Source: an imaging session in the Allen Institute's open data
# The start and the end of a drink in the upper layers of motor cortex

For 27 minutes, one neuron in a mouse's motor cortex controlled the animal's access to water. That neuron did not learn the job. It burst about twice a minute from start to finish, and 15 of the 34 rewards arrived without the help of a clear burst.

The other neurons in the field were much more orderly. Of 20 recorded alongside it, 15 followed the act of drinking. One group fired as the spout came within reach and licking began, whether or not water came. Another peaked only after the licking had stopped, and responded much more strongly if there had been water. A third fell quiet during the drink and stayed low well into the next trial. Because the spout usually crept forward and often stopped just short, this poorly performed session helps to pull apart approach, action and outcome, which a quick success packs into about a second.

## The cells and the task

The 21 neurons lay 125 micrometres deep in primary motor cortex, in upper layer 2/3, of a six-month-old male mouse. They carried the slow calcium indicator GCaMP6s, genetically targeted to excitatory cells, and were imaged about 19 times a second. Excitatory cells in this layer are known to combine sensory and thalamic input and to drive the layer 5 cells that carry motor output. Activity is given here as the percentage rise of fluorescence above a cell's baseline, an approximate size because background light was not subtracted. It reflects spiking but outlasts it by a second or so.

Each trial began with a tone. Whenever the fluorescence of one chosen cell, the conditioned neuron, exceeded a threshold, it drove a motorised spout towards the mouth in steps of about 0.7 mm. Nine steps within ten seconds earned water at the next lick. The tongue could already reach the spout at step eight. The spout then stayed in place until the next trial, so the mouse ended each drink itself.

Of 107 trials, 34 ended in water. A rewarded bout of licking typically lasted 2.4 seconds, at about seven licks a second. In eight more trials the mouse licked a spout that came within reach as time ran out and never paid; these are the dry bouts. The cells were also recorded for 15 minutes of rest, before and after the task, when licking was not logged. The mouse sat head-fixed in a tube, so there was no running to measure, and its earlier training is not recorded.

All measurements below come from this one session. The experimenter picked the cells by hand, so their proportions are not a census of the layer.

## Eleven neurons pass through a drink in a fixed order

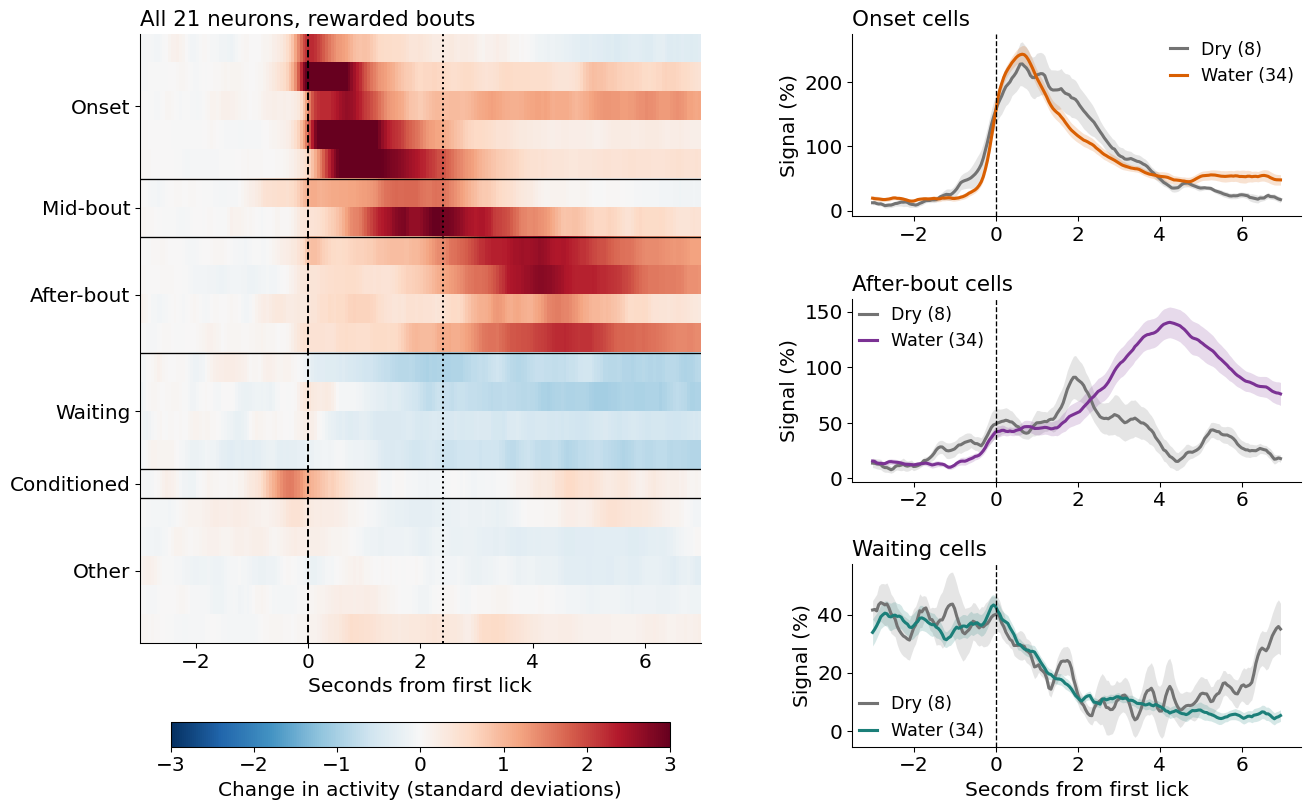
On the left, each row is one neuron; the dashed line marks the first lick and the dotted line the typical last lick. On the right are group averages, with their standard errors, for rewarded and dry bouts.

Five **onset cells** peaked within 0.9 seconds of the first lick, rising by about 110 to 420%. As a group they responded in all 34 rewarded bouts. They marked the start of licking much more than its continuation: four of the five had sunk to a third of their peak or less by the time the tongue stopped. Two **mid-bout cells** peaked at about 2 seconds. Four **after-bout cells** rose by 70 to 210% and peaked at 4.1 to 4.6 seconds, when the licking was over.

Four **waiting cells** did the opposite. They were active between drinks, whether or not the spout could move, and dropped once licking began. The conditioned neuron rose just before the first lick, as expected of the cell that brought the spout in. The remaining five showed no reliable change.

The order was stable. Peak times of the eleven excited cells in odd-numbered bouts predicted those in even-numbered bouts with a rank correlation of 0.98. Each of the 15 responses stood out from the same trace shifted randomly in time (p < 0.005).

Licking moves the brain and brightens the surrounding mesh of axons and dendrites, so both need considering. Sideways movement during licking was typically half a micrometre, against 0.4 beforehand, and the shift in depth was about one micrometre. That is small beside a cell body. A shared glow may explain the small early shoulder in the after-bout cells. It cannot readily make different cells peak four seconds apart while others dim.

The sequence is probably not a chain in which each group triggers the next on a fixed schedule. The next two findings suggest that its two ends are set off by separate events.

## The onset cells fire when the spout comes within reach

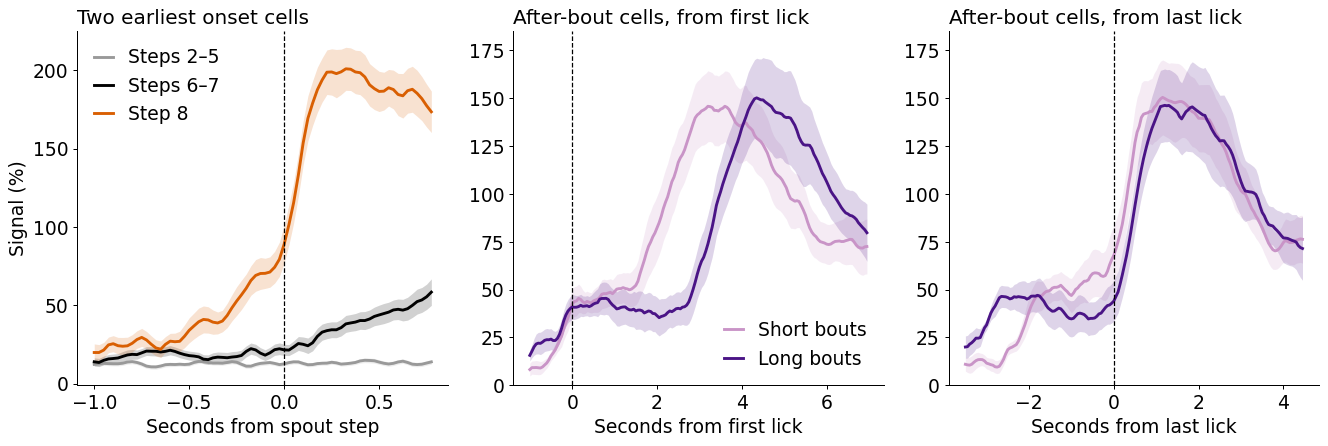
The left panel shows the two earliest onset cells around single steps of the spout. They ignored steps two to five, changing by 1% or less. Steps six and seven, when step eight did not follow at once, raised them by 11 and 15%. Step eight raised them by 131% within about a third of a second. The motor makes the same movement each time, so the cells were responding to where the spout had arrived, or to what the mouse then did.

The tongue touched the spout a median of 0.20 seconds after step eight, and never sooner than 0.11 seconds. The two cells reached half their peak about 0.2 seconds before that touch, give or take a tenth of a second. About a quarter of their rise came in the half second before step eight, when steps six and seven had often just occurred. There was no long build-up over the trial.

A plausible mechanism is that touch, carried from the whiskers or face through somatosensory cortex, meets a circuit that is ready to launch the tongue. In the published version of this task, a pole on the spout tells the whiskers how close it is (Daie and colleagues, 2026, bioRxiv preprint). These data cannot say whether the early signal is the touch or the command. The sensor registers only licks that land, and the tongue must start moving before then.

The onset cells were not interchangeable. On trials with no tongue contact, the one with the largest response still fired strongly in 8 of 29 cases where the spout got to step six or beyond, against 1 of 32 where it stayed farther away. It also responded more when the spout crept in than when a burst rushed it in (406 against 258%). Another onset cell fired strongly in only 1 of those 61 contact-free trials. One guess is that the first follows the effort of reaching for a distant spout, including licks into empty air, while the second needs contact.

## The after-bout cells wait for the last lick

A cell that peaks four seconds into a drink could be responding slowly to its start, responding to the water, or responding to its end. Natural variation in bout length favours the end, as the middle and right panels above show.

The longer half of the bouts lasted 0.84 seconds more than the shorter half. In those long bouts the after-bout cells rose 1.25 seconds later, although the water came only 0.33 seconds later. Measured from the last lick, the two responses nearly coincide. They reached half height 0.3 seconds after the last lick, peaked at 1.2 seconds and stayed above half height until 3.6 seconds. The group responded after 32 of the 34 rewarded bouts.

The last lick was also the best anchor for predicting the time course of a single bout from all the others. It gave a correlation of 0.63, against 0.52 for water delivery and 0.48 for the first lick. The advantage over water delivery is modest (p = 0.04). Individual bouts were variable, and their rise times alone tracked bout length only loosely (correlation about 0.3).

The rig also triggered a light pulse, apparently a masking flash, at the end of every trial. It began 2.2 seconds after the water, close to the time when licking usually stopped. That pulse alone did not drive these cells. On trials without licking it changed their signal by only 3%.

Motor cortex activity locked to the end of drinking has also been seen in the published version of this task (Daie and colleagues, 2026). Elsewhere in the motor system, cerebellar Purkinje cells ramp before both the start and the end of a bout (Gaffield, Sauerbrei and Christie, 2022, eLife). The cells here mostly rose after the end, so they are unlikely to be the stop command. They more probably follow what comes next, such as swallowing, jaw movement or a change of posture. Release from inhibition that lasted through the bout could also contribute.

## Water matters most to the end of the sequence

The eight dry bouts, grey in the first figure, show what changes when no water comes. The onset cells as a group changed little. They rose by 193% in the first second of dry bouts and by 204% in rewarded ones. Within that average, however, two of the five were about 40% weaker in dry bouts, when the tongue also landed less often. The mid-bout cells gave about half their usual response. The waiting cells dropped to the same level in both.

The after-bout cells told the two apart most clearly. Between 0.5 and 2.5 seconds after the last lick they rose by 126% if there had been water and by 49% if there had not (p = 0.005). Their response to dry bouts was also briefer, and came earlier, as those bouts ended earlier.

Dry bouts typically lasted only 1.4 seconds, but duration is an unlikely explanation. Among rewarded bouts, length had no bearing on the size of the response (rank correlation 0.01), and the nine shortest still gave 122%, against 41% for the five longest dry bouts. Water was not the only difference, though. Dry bouts held 4 to 9 licks rather than 10 to 25, and they ran into the light pulse earlier.

These cells are not pure reward detectors. Two of the eight dry bouts were followed by nearly full responses, and eight is a small sample. The simplest reading is that the end of licking sets their timing, while a real drink makes the response larger and longer. Water in the mouth calls for more swallowing and mouth movement, which would give this result without any signal of value.

## The waiting cells carry a drink into the next trial

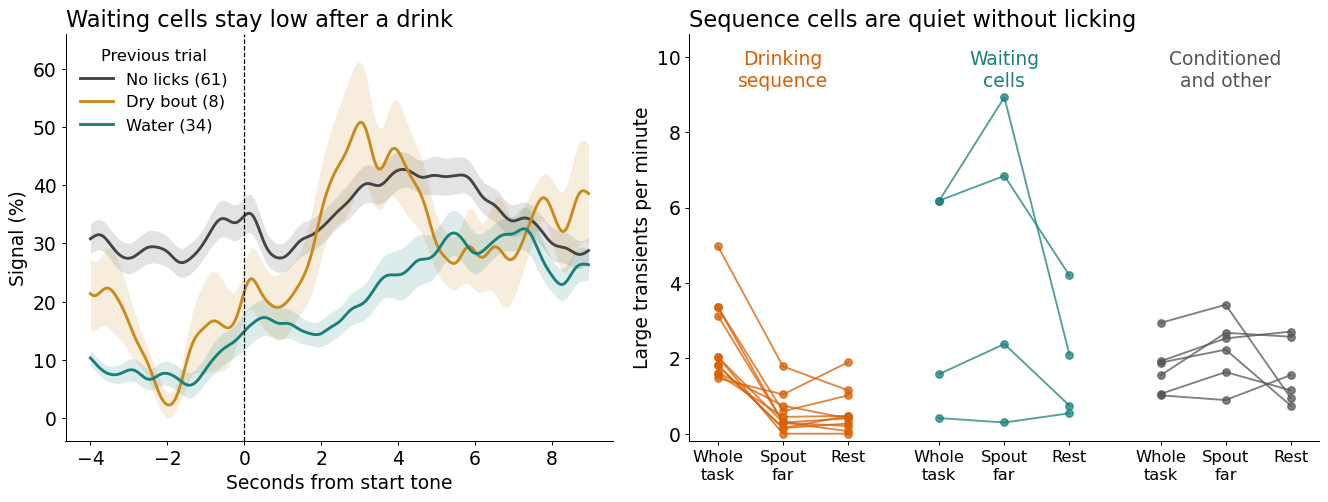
The left panel follows the four waiting cells across the start of a new trial. They had averaged 35% above baseline before licking and fell to 9% two to five seconds after the first lick. They dropped in 31 of 34 rewarded bouts.

They stayed down longer after water. Seven to ten seconds after the first lick they had reached only 14% if the bout was rewarded, against 42% if it was dry. The next tone came about 2.4 seconds sooner after a dry bout, so the fairer comparison starts from that tone, and the difference survives it. Over the first five seconds of the new trial the waiting cells averaged 19% after water, against 35% after either a dry bout or a trial without licking. After a dry bout they rebounded about two seconds into the trial. After water, drunk some seven seconds before the tone, they took about seven more seconds to catch up with trials that followed no licking.

Slow drift does not account for this. The cells were lower in 29 of 34 trials that followed water than in nearby trials that followed no licking. Nor does the indicator's slow decay, which prolongs a rise but cannot hold a cell down for ten seconds.

Suppression during licking is known from premotor cortex, where it was found in about 15% of responsive putative pyramidal cells (Giordano and colleagues, 2023, Journal of Neuroscience). Traces of the previous trial's outcome have been reported in layer 5 of mouse motor cortex during reaching (Levy and colleagues, 2020, Neuron). Here the previous drink shows as missing activity in upper-layer cells.

Local inhibition recruited by the drinking cells could produce the initial drop. The long tail more probably reflects a change of state, in which a mouse that has just drunk stops fidgeting or attending to the spout. Body movement and pupil size were not available, so this remains a guess. The carry-over had no evident cost: 35% of trials after a reward succeeded, against 30% of the others.

## At rest, the drinking cells do not assemble

The right panel above counts large transients, those that at least doubled a cell's fluorescence. The eleven sequence cells averaged 2.5 per minute during the task and 0.6 at rest, and ten of them slowed. Their resting rate was about the same before and after the task, so fading of the signal does not explain it. They were just as quiet within the task, at 0.5 per minute, on lick-free trials in which the spout stayed far away. Being in the task was therefore not enough to rouse them.

The waiting cells stayed active on those trials, but slowed at rest, from 3.6 transients per minute over the whole task to 1.9. The six cells outside the drinking groups, including the conditioned neuron, kept their average pace, at 1.8 and 1.7 per minute.

The onset cells never produced their joint burst at rest. Their average signal peaked at 269% in a typical drink and 129% in the weakest one, yet never passed 87% in 15 minutes without the task. The mean correlation between pairs of sequence cells fell from 0.34 to 0.10, partly because quiet cells give little to correlate.

Some structure did persist. The waiting cells were about as correlated with one another at rest as in the task (0.17 and 0.20). Across all pairs, the resting pattern of correlations moderately resembled the task pattern (0.41), although shared background fluorescence could contribute to that.

The drinking cells therefore probably depend on input that arrives with the spout and the act. They did not ignite as a group on their own, although local connections could still amplify that input once it comes. The waiting cells may share an input that fluctuates with or without a task.

## The conditioned neuron was rewarded but did not change

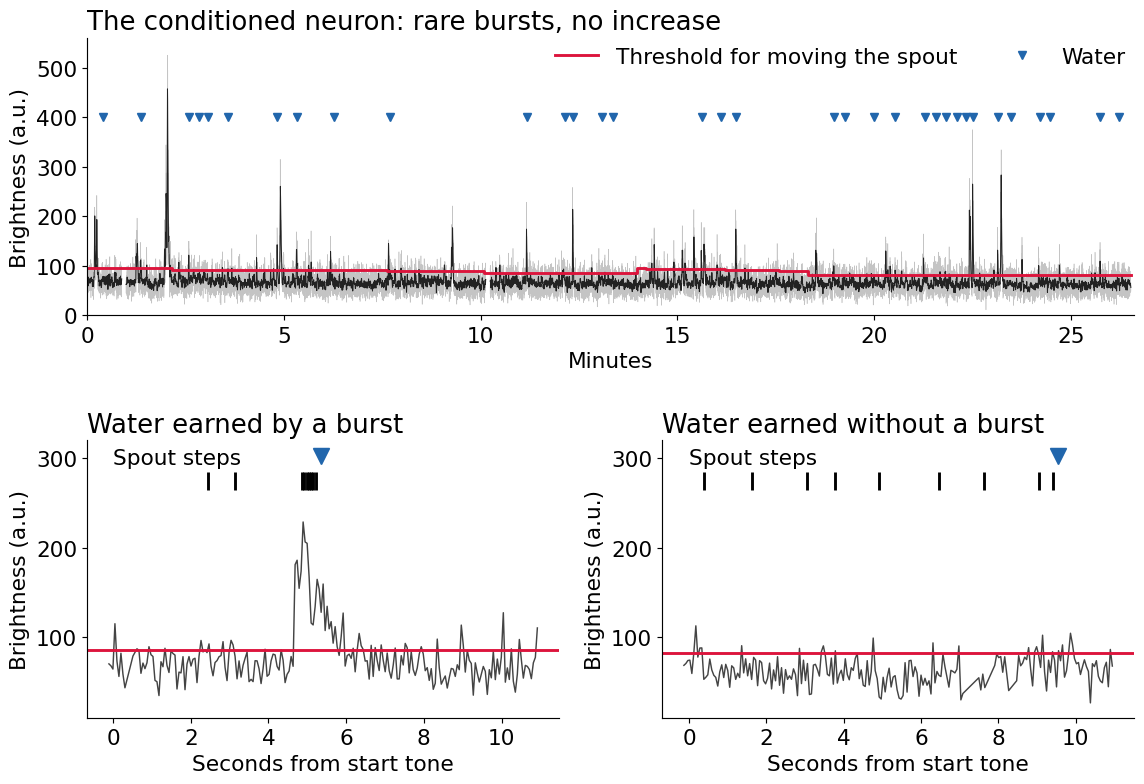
The upper trace shows the conditioned neuron over the whole task, frame by frame in grey and smoothed in black. Success doubled, from 24% of the first 74 trials to 48% of the last 33, which looks like learning. But at about trial 75, in the last of eight adjustments, the threshold was lowered to its easiest setting of the day, and the neuron carried on as before. It produced 1.9 clear bursts per minute both before and after the change, fewer than the 2.7 to 3.9 it produced at rest.

In a typical trial, the time its signal spent above the threshold in force rose from 9 to 15%. Against a fixed threshold, that time went from 8 to 7%. Its bursts were not aimed at the useful part of the trial either: 63% of the 51 bursts began while the spout could move, a period that filled 61% of the session.

The lower panels show the two routes to water. A burst could sweep the spout in within a second, and bursts supplied most of the steps in 12 rewarded trials. In 15 others, no step coincided with a clear burst. The threshold lay only about 1.3 to 2 noise standard deviations above the resting signal, so small flickers kept the spout creeping forward. Only 19% of all steps occurred around bursts. A looser definition of a burst raises that to 27% and still leaves ten rewards without one. The flickers probably mix measurement noise, background fluorescence and isolated spikes.

This differs from the usual result. Across many sessions of this task, conditioned neurons roughly doubled their activity within 40 trials, and most spout movement came in the last second before reward (Daie and colleagues, 2026).

Bursting did pay: water came in 20 of the 30 trials with a burst while the spout could move, against 14 of the 77 without. One guess is that those pairings were too few. A learning rule that strengthens whatever was active before a reward has little to work with when bursts are rare and many rewards come without them. The cell was also barely coupled to the strong drinking sequence around it (mean correlation 0.08), so licking offered no easy way to drive it. One session cannot prove that explanation. It does show that this patch of cortex marked the start and the end of each drink, and behaved differently for seconds after water, while the cell on which the water depended stayed as it was.

